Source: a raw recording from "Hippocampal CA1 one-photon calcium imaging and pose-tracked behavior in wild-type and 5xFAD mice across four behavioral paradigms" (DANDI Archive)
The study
An open dataset of 201 sessions from 47 mice, imaged through a GRIN lens with a head-mounted miniscope in three open-field paradigms and a contextual fear task; in some paradigms mice received saline or the NMDA-receptor blocker MK-801. It was collected to study how CA1 cells represent place, movement, objects and context.

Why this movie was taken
It is one memory test of many. A freely moving wild-type female, 12 months old, is back in a chamber first explored 14 days earlier and where, 7 days earlier, she got a footshock, then saline. No shock or injection today. GCaMP6s brightens as calcium rises in active neurons. Left: fluorescence at fixed contrast. Right: local rise above each pixel's 30th percentile in this clip, diffuse background removed, black 0 to white +31.7%; field-wide changes show only on the left. Pixels 2.5 µm; 178 frames, each averaging 10 raw frames (about 0.34 s), rigidly motion-corrected; 0-59.43 s, starting 8 s into the session. Behaviour is not shown; scored freezing: 0-1.6, 9.6-12.1, 12.7-13.8, 14.2-16.8, 20.9-23.1, 27.3-28.4, 28.8-30.0, 33.6-37.8, 38.7-41.8, 42.5-46.2, 47.4-59.4 s.

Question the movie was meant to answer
Which CA1 cells change in calcium signal, when and where, and does this relate to moving or freezing?

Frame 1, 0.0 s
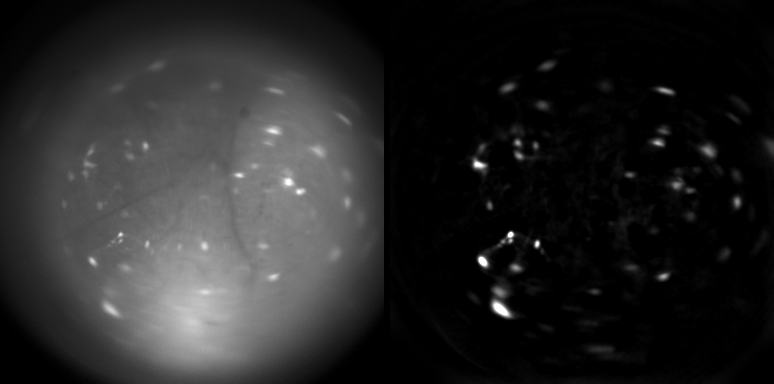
This is dorsal CA1, where pyramidal cells integrate input from CA3 and entorhinal cortex while local interneurons restrain them. When a cell fires a burst, voltage-gated channels and NMDA receptors admit calcium. GCaMP6s binds it and brightens, then fades over a second or more, so the signal lags and smooths spiking. In other work, only a sparse subset of CA1 pyramidal cells is active in any one place or context. Here the mouse is back where she was shocked a week ago, and the test is which cells become active as she alternates between moving and freezing.

She is scored as freezing now, yet CA1 is not silent: a few dozen scattered cells stand above their own low level while most of the field stays dark. The strongest lie on the side away from the long, dark, light-absorbing vessel. There, compact bright bodies are joined by thin, beaded processes, probably calcium-filled dendrites, though one frame cannot assign them to a cell or type. Two cells beside the vessel glow in raw fluorescence but rise only modestly, suggesting high resting signal or expression. Lens distortion probably stretches the peripheral cells. Whether these transients are rising or decaying from earlier movement is still unknown.

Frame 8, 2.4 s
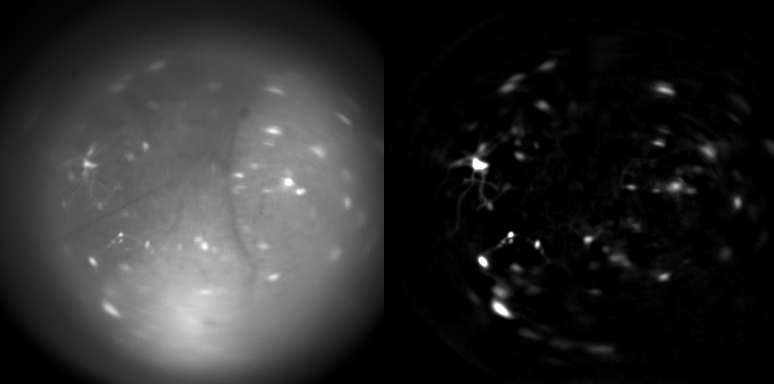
As the mouse comes out of freezing, scored as ending at 1.6 s, CA1 shifts from slow fading to broad recruitment. The raw glow of the whole field, which sums neuropil and out-of-focus cells, sinks during the freeze and then climbs about 15% between 1.3 and 2.4 s as the video motion score jumps. Population firing that rises with movement is the likeliest cause, though focus and blood-volume changes also alter such background (PMC5871355).

Between 1.7 and 2.0 s, one fading cell far from the vessel abruptly brightens, and its soma and long, branching processes all fill with calcium within about a frame. A strong spike burst, with action potentials spreading back into the dendrites, probably explains this. Its radiating dendrites, lying flat in the focal plane, suggest an interneuron of stratum oriens; in other work most such cells fire more during locomotion but also during immobility (PMC6428725). Pyramidal basal dendrites remain possible.

By 2.4 s, a looser group of cells on both sides of the vessel has joined, while the beaded processes barely change. The timing fits movement onset, but one transition cannot establish the link.

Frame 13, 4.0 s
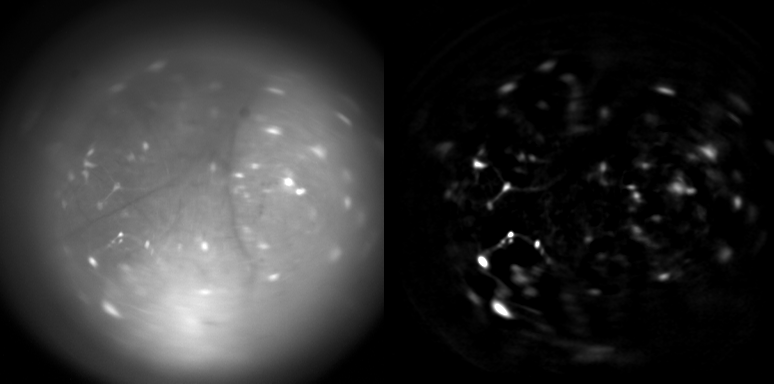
With the mouse out of scored freezing and the motion score at its highest, CA1's population signal keeps rising: the raw glow of the whole field is about 26% above its freeze low by 4.0 s. Within it, strong activity passes from one small set of cells to another. The branching cell that burst near 2.0 s is now clearing its calcium: its long dendrites fade almost to background by 3.0 s, while its soma dims more slowly and still glows at 4.0 s. Thin processes, with much membrane for little volume, probably extrude calcium faster, though they were also dimmer to begin with.

As it fades, a neighbour toward the vessel brightens from about 3.0 s and fills a long, sparsely branched process. A small body I had taken as part of the first cell's arbor stays lit and joins this neighbour, so it probably belongs there. Overlapping processes do not prove that one cell drives the other.

Beside the vessel, one cell peaks near 2.7-3.4 s, then fades as an adjacent one rises by 3.7 s. Such turnover could follow position or speed. The beaded processes remain bright, suggesting sustained firing or persistently high calcium.

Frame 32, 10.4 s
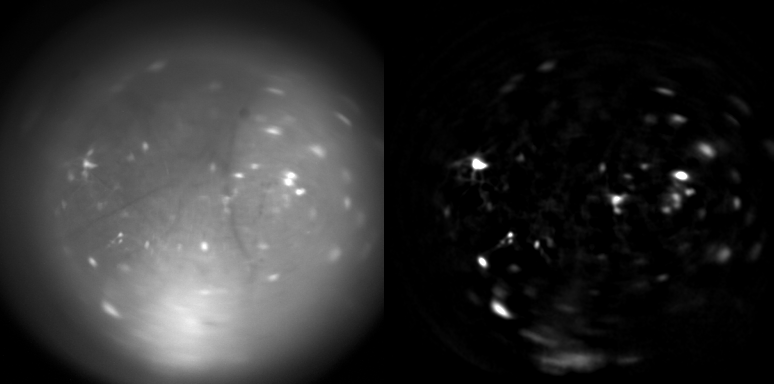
CA1 keeps handing activity between small sets of cells, and the turnover continues into the next scored freeze, which starts at 9.6 s. The glow of the whole field stays high while the mouse is out of scored freezing, then starts to fall within a frame or two of that freeze, so the summed population signal drops even as single cells fire. The two branching cells clear most of their calcium by 6.0-7.4 s, while modest transients appear in scattered cells around and beyond the vessel. By 8.4 s, a cell beyond the vessel, beside two persistently bright ones, brightens strongly and stays lit. By 9.4 s, a forked cell beside the vessel has joined it.

The branching cell that burst near 2.0 s is rising again at 9.4 s, just before the freeze, and is brighter at 10.4 s, with fine processes visible around its soma. It has now been active near both a freeze ending and a freeze beginning, which weakens any simple movement-driven reading. Slowing, position or arousal could contribute, as could chance.

The beaded group is no longer steady: two of its bright bodies lose about a third of their raw signal between 4.0 and 10.4 s, more slowly than one burst clears, so its sustained firing is probably winding down.

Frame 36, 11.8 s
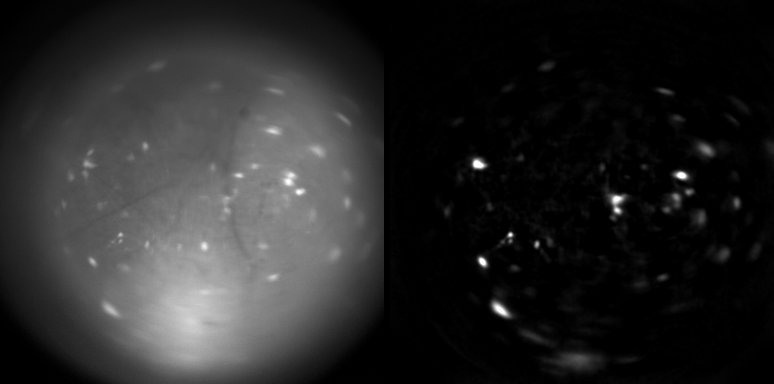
As the freeze continues, CA1's population signal drains away, yet a small group beside the vessel becomes more active. The glow of the whole field has fallen about 14% from freeze onset by 11.8 s, over the couple of seconds expected if broad firing stopped and the indicator then cleared; a focus change could add to this. The branching cell far from the vessel loses most of the calcium in its fine processes by 11.1 s, while its soma is smaller and dimmer but still lit at 11.8 s. This matches its earlier decay and suggests that its burst around freeze onset has ended. Several cells toward the field's edge, beyond the vessel, also dim.

Beside the vessel, the forked cell brightens slightly by 11.1 s, and a compact body next to it rises with it; both remain lit at 11.8 s. Slow indicator decay cannot explain a new rise more than a second into scored freezing, so these cells probably fired while the mouse was immobile. Shared input could recruit both, but the second body may be another part of the same cell. The beaded bodies ease only a little.

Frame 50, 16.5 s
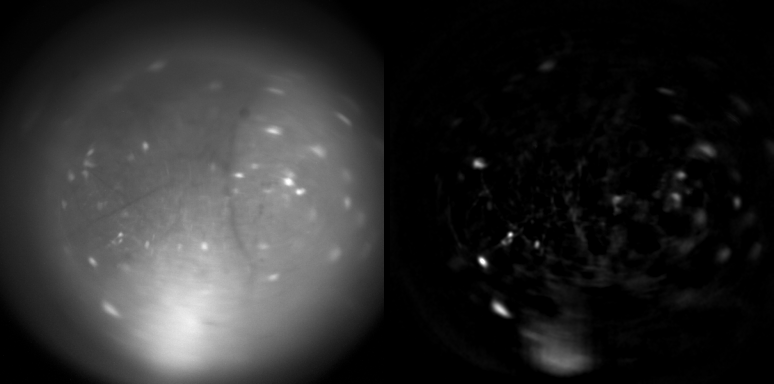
A broad calcium rise begins on one side of CA1 during the freeze scored from 14.2 s, replacing the cell-by-cell turnover. Between 14.8 and 16.5 s the raw glow there strengthens by about 15%, while the rest of the field stays near its freeze low until about 16 s and has barely begun to rise; by 16.5 s a mesh of fine processes stands out across the centre. These are probably basal dendrites and pyramidal axons in stratum oriens and alveus, with out-of-focus cells adding haze. Many neurons firing together could cause this. In other work, CA1 synchronises during immobility in sharp-wave ripples, but this movie is too slow to show them. The bright cells and vessel stay in place, though a small focus change remains possible.

Before this, one cell just beyond the vessel, silent until now, flares at 13.4-13.8 s, late in the preceding freeze. The forked cell and its companion dim by 13.4 s and rise together by 14.1 s, again hinting at one cell or shared drive. The branching cell dims, then flares from 14.4 to 14.8 s with its processes, shortly into the freeze, further weakening a movement-driven reading. Both fade by 15.8 s, although background removal may exaggerate this.

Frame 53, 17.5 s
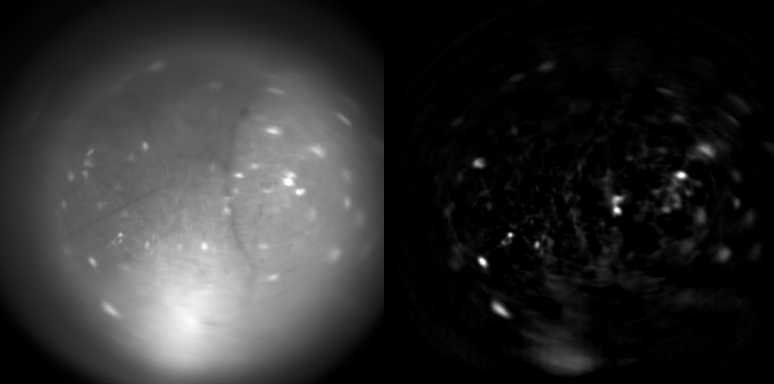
As the freeze ends, scored at 16.8 s, CA1's broad calcium rise stops being one-sided and spreads through the whole field, while individual cells become active again within it. The raw glow of the field climbs about 10% between 16.5 and 17.5 s, starting just before the scored end, and the motion score rises in the same two seconds. The edge, which rose first, holds its raw level, and the fine mesh now extends across the vessel. Renewed population firing with movement or arousal is likely; focus change remains possible.

The forked cell beside the vessel brightens by 16.8 s, its companion body follows by 17.1 s, and by 17.5 s the companion is the brighter of the two. That stagger weakens my one-cell idea, since a spike burst usually fills a soma and its nearby dendrites within one frame; two cells with shared input now seem likelier. The pair has already risen inside two freezes, so it does not simply follow immobility or movement.

Beyond the vessel, the cell beside the two persistently bright ones also rises from about 17.1 s, probably the one that lit up near 8.4 s.

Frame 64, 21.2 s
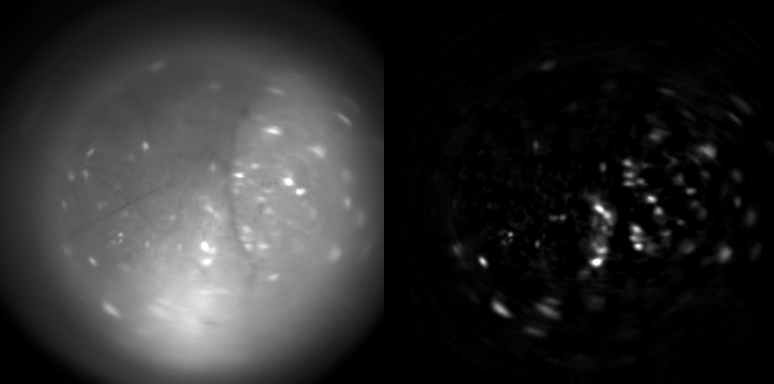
CA1 now recruits cells cumulatively instead of handing activity from one small set to the next. As the forked cell and its companion fade by 18.1 s, two cells beyond the vessel light up, and a third joins by 18.8 s; at 21.2 s the first two are still strongly lit and the third faintly. One of them dims by 19.1 s and climbs again by 20.1 s, so repeated firing, not only slow clearance, keeps it lit. Nearer the vessel, a cluster grows cell by cell between 19.5 and 20.5 s. Then, on its other side, a compact body and a hazy strip brighten from 20.5 s, with another bright body in the strip by 21.2 s.

Most of this recruitment precedes the freeze scored from 20.9 s, so freezing cannot have started it; the motion score is raised and the glow of the whole field remains high meanwhile. The fine mesh and edge haze fade, which allows a small focus change, but staggered onsets favour real activity. Neighbours joining one after another could reflect shared input or, more speculatively, a slow local calcium wave, reported in CA1 with some virally delivered indicators (PMC11265795), though no clean front is visible.

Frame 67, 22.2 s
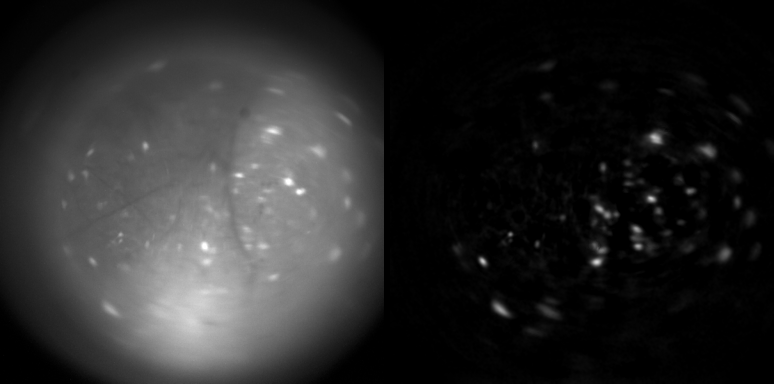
CA1 stops accumulating active cells early in the freeze scored from 20.9 s, and both the recruited group and the wider population signal decay. The raw glow of the whole field drops about 8% between 21.2 and 22.2 s, as it did after the freeze near 10 s. Beside the vessel, the compact bodies and hazy strip that had just lit up fade steadily from 21.5 s, the upper body more than the lower, while the round, persistently bright cell next to the lower body barely changes. That contrast favours an ended spike burst over a focus shift. The strip's haze probably came from its cells' processes or from deeper cells firing with them. The clusters beyond the vessel dim more gradually.

One distant site does the opposite: beyond the vessel, next to an elongated bright cell, a body rises from a faint glow to near its peak by 21.5 s and is still lit at 22.2 s. This fits a fresh burst near freeze onset, though its striped appearance leaves open whether it is one cell or several. With no spread from the strip into adjacent tissue, my slow-wave idea weakens and selective input seems likelier.

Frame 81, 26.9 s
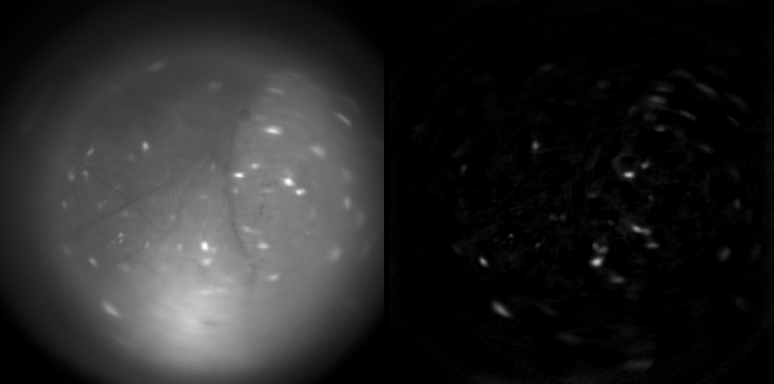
CA1 returns to brief handovers as the mouse leaves the freeze scored until 23.1 s. The group recruited around 20-22 s keeps clearing its calcium, and the body that burst beyond the vessel near 21.5 s is mostly gone by 23.8 s. During unscored time, a new set replaces it: a close pair of small bodies on the near side of the vessel rises at 23.8-24.5 s and fades by 26.2 s, and a site beside the elongated bright cell flares at 24.5 s. Two cells just beyond the vessel also appear at 24.5 s, and one brightens further by 26.9 s.

The lower compact body of the earlier strip is nearly dark by 25.2 s, then becomes the strongest local signal at 26.2 s. This fresh rise means it fired again, outside scored freezing, so it is not tied to immobility; place or arousal could drive it, but neither is shown. Arcs and dark rims around several cells suggest slight tissue shift, so fainter changes there are uncertain. By 26.9 s fewer cells are lit, shortly before the next freeze.

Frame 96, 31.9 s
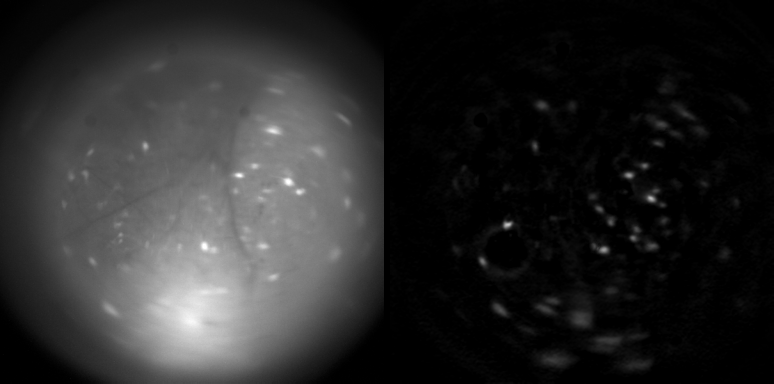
CA1 quietens through two short freezes, then recruits widely after the second, scored to 30.0 s. The compact body that fired near 26 s clears most of its calcium by 28.5 s, while the small body beside the round bright cell rises. A string of cells nearer the vessel also brightens by 28.5 s and outlasts the following freeze, so immobility does not silence CA1 uniformly.

From 30.2 to 31.9 s, cells beyond the vessel rise at staggered times. The glow of the whole field, at its low through both freezes, climbs about 11% from 29.5 s as the motion score rises, and more strongly at the edge around one hotspot. Many neurons firing together, including deeper ones, could explain this, with renewed movement or arousal driving them. A similar edge glow rose during the freeze near 16 s, so its return outside scored freezing weakens my ripple explanation.

The dark, ringed disc over the beaded processes appears abruptly at 30.6 s and probably reflects a shadow displaced by motion correction. It does not explain their dimming: the large beaded body had already lost over two thirds of its raw signal since 4 s, a slow fall in calcium. Yet a neighbouring body at the disc's rim flares at 30.9-31.2 s, so the site can still respond.

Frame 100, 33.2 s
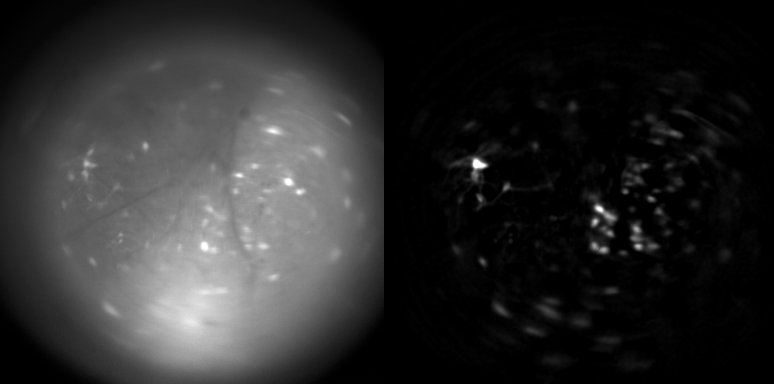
CA1 now bursts strongly in two places before the freeze scored from 33.6 s, while the glow of the whole field climbs a further 7% or so with the motion score still high. Beside the vessel, an elongated cell group rises at 32.2 s and peaks near 32.6 s; neighbours on its near side join by 32.9-33.2 s as the first eases, and cells beyond the vessel stay lit or rise. Far from the vessel, the branching cell flares by 32.6 s, filling its soma and dendrites within about one frame, as near 2.0 s. Its soma keeps brightening while its finest processes begin to fade, again consistent with faster clearance there.

Its neighbour's long process strengthens until 33.2 s but was already faintly visible before the flare. The branching cell therefore probably did not trigger it, and shared input seems likelier. Locomotion or arousal could supply that drive, and the rising field glow fits a broad input.

The edge hotspot weakens, and the ringed disc vanishes within a frame, supporting an optical cause. The body at its rim survives the change and then decays over about a second, as a real transient should. The older beaded bodies stay dim.

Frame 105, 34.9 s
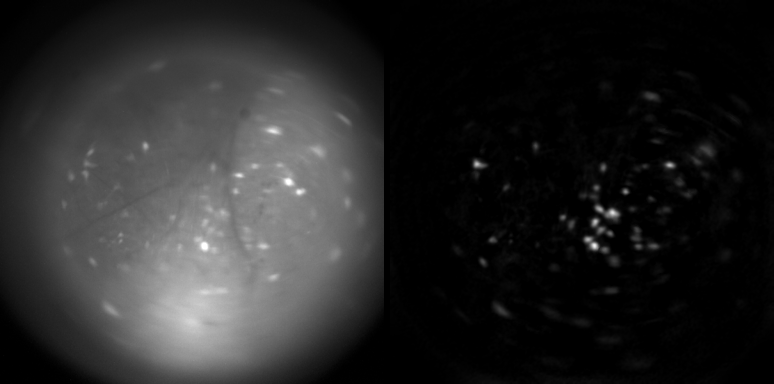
CA1 carries its burst into the freeze scored from 33.6 s, recruits a few more cells, then quietens as a whole. Far from the vessel, the branching cell's finest processes and its neighbour's long process have largely faded by 33.9 s, while its soma is still lit at 34.9 s. That is the decay seen after its earlier flares, so its strong firing has probably ended.

Beside the vessel, a cell on the vessel side of the active cluster jumps to near its peak at 33.9 s, too close to freeze onset to assign to either state. At 34.2 s a close pair appears on the cluster's other side, a cell beyond the vessel flares, and a body among the beaded processes lights up with a faint, short-lived process. These later onsets suggest fresh firing during early immobility.

By 34.9 s most active cells have dimmed, and the glow of the whole field has fallen about 10% within a second. A similar fall followed the freezes near 10 and 21 s. Its time constant of roughly 1.5 s suits indicator decay after broad firing stops, so the drop fits a population signal that falls with immobility, though a focus change could contribute.

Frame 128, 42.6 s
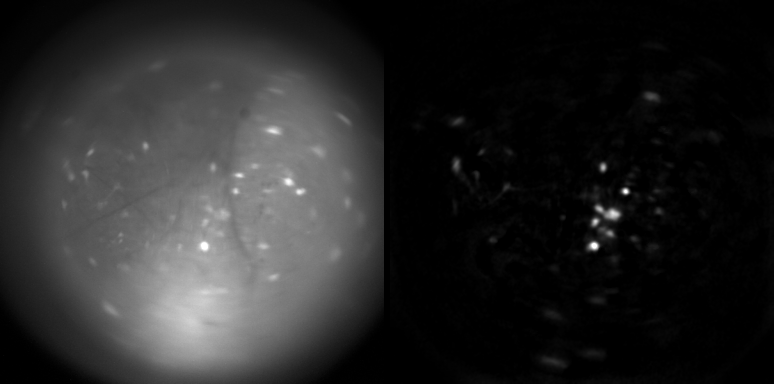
CA1 narrows from broad recruitment to a few persistently active cells as freezing comes to dominate, with brief joint rebounds. Most cells dim by 36.3 s and the field's glow reaches a low, but from 36.9 s the cluster beside the vessel and the branching cell brighten again, peaking near 37.9-38.3 s. The whole field rises with them, starting more than a second before the freeze's scored end at 37.8 s, so this is a population event, perhaps arousal or small movements before she resumes moving. The cluster fades by 40.0 s, blips at 41.0 s and is strong again at 42.6 s, just after a brief unscored gap. Meanwhile the round cell below it and two small cells nearer the vessel stay lit, suggesting repeated firing; the round cell, which I treated as nearly constant, is clearly modulated.

Far from the vessel, the branching cell is dim by 38.9 s, while two neighbours show bodies and long processes. The ringed disc also returns, so tissue shift may have exposed them. Yet at 40.0 s only one keeps its long process, and at 41.3 s mainly the other does; this alternation favours separate calcium transients over focus alone. Most cells beyond the vessel are now quiet.

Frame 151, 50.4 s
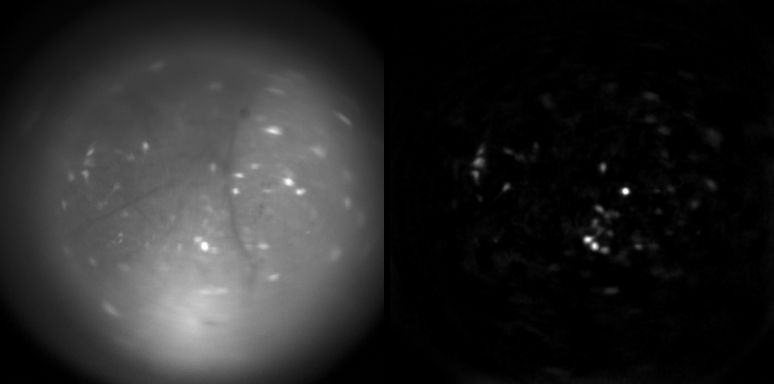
CA1 stays active through the longer freezes, with separate groups firing in turn. The cluster beside the vessel clears most of its calcium by 45.0 s, just as the branching cell, dim at 44.0 s, flares through its soma and dendrites within one frame. That is about 2.5 s into scored freezing, while the field's glow is near a low, so neither locomotion nor a population surge is required to drive it. Its arbor fades by 46.3 s, with the soma following, as after earlier bursts.

At 45.7 s, half a second before the freeze's scored end at 46.2 s, the cluster rises again and cells beyond the vessel join it. The whole field brightens with them to a peak near 47 s, so shared drive is likely. The ringed disc's return leaves their faintest changes uncertain.

Once freezing resumes at 47.4 s, this wider group and the field glow fade gradually, while the branching cell's neighbour refills its long process and peaks near 49.0 s. From 50.0 s a body touching the round cell lights up within two frames. It lies on the opposite side from the compact cell that fired near 26 s, so it is a different neuron, recruited alone well inside the freeze, while two small cells near the vessel stay lit.

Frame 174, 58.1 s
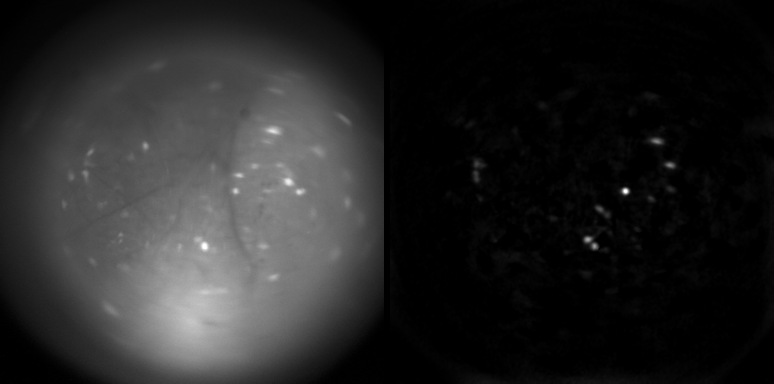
CA1 goes through a full cycle of recruitment, near-silence and renewed firing within one uninterrupted scored freeze. At 51.7 s, more than four seconds in, the cluster beside the vessel brightens and cells just beyond the vessel join it, while the glow of the whole field rises about 6% by 52.0 s. This is too late to be lag from earlier locomotion, but the motion score is not quite zero, and in other work small facial movements and arousal recruit some CA1 cells during immobility (PMC13400744). By 54.4 s nearly all have cleared their calcium, the field is at a low, and the branching cell's neighbour has lost its long process. The body touching the round cell is almost gone by 53.1 s yet lit again at 56.7 s, while the round cell stays sharp; this supports a second burst over a focus shift.

Beyond the vessel, a cell that flared near 34 s fires alone at 55.4-55.7 s and fades, with the field still quiet; another near the elongated bright cell follows by 58.1 s. Internally generated input, perhaps from CA3, could drive such sparse firing; recall of the shock context is only a guess.

Of the two small cells near the vessel, only one stays strongly lit, suggesting sustained firing or slow clearance; the other has faded by about 54 s.

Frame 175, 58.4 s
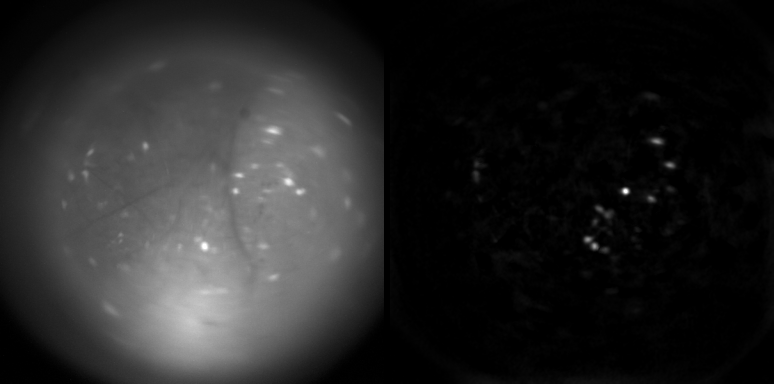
CA1 begins recruiting the area beside the vessel again, eleven seconds into the same scored freeze. Within one frame, several small bodies between the round cell and the cluster rise, and a faint one appears on the round cell's vessel side. Just beyond the vessel, a cell that was barely visible at 58.1 s brightens clearly. The round cell, the compact body touching it and the lit small cell near the vessel hardly change, which favours local activity over a general focus shift, although the dimmest new bodies could reflect slight tissue movement.

This looks like the start of a second wave of joint activity within the freeze, after the one near 51.7 s. Shared excitatory input, perhaps from CA3, is a plausible drive, but one rising frame cannot show that the cells fire together. At the beaded site far from the vessel, calcium eases slightly meanwhile, so the rise is not field-wide.

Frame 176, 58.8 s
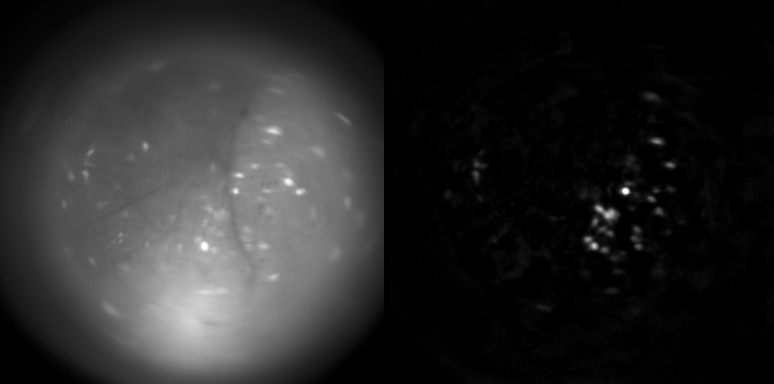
CA1 now fires a clear second wave of joint activity, more than eleven seconds into scored freezing. The bodies that began to rise beside the vessel at 58.4 s strengthen together: the upper cluster goes from faint to one of the strongest local signals, and the smaller bodies between it and the round cell follow. Just beyond the vessel, a short row of cells lights up in the same frame, with weaker rises farther out. Far from the vessel, the branching cell also brightens modestly.

The raw glow of the whole field, edge included, jumps about 6% in this one frame, so the cluster is the visible part of a population-wide rise rather than an isolated local event. Shared excitatory drive is therefore likelier than chance. It cannot be lag from locomotion before the freeze, but small movements below the freezing threshold, or arousal, are not excluded.

The round cell and the lit small cell near the vessel change little, which argues against a simple brightening of everything. A faint ringed disc near the beaded site again suggests slight tissue shift, leaving the dimmest changes uncertain. Sharp-wave ripples could produce such coactivation, but this frame rate cannot test that.

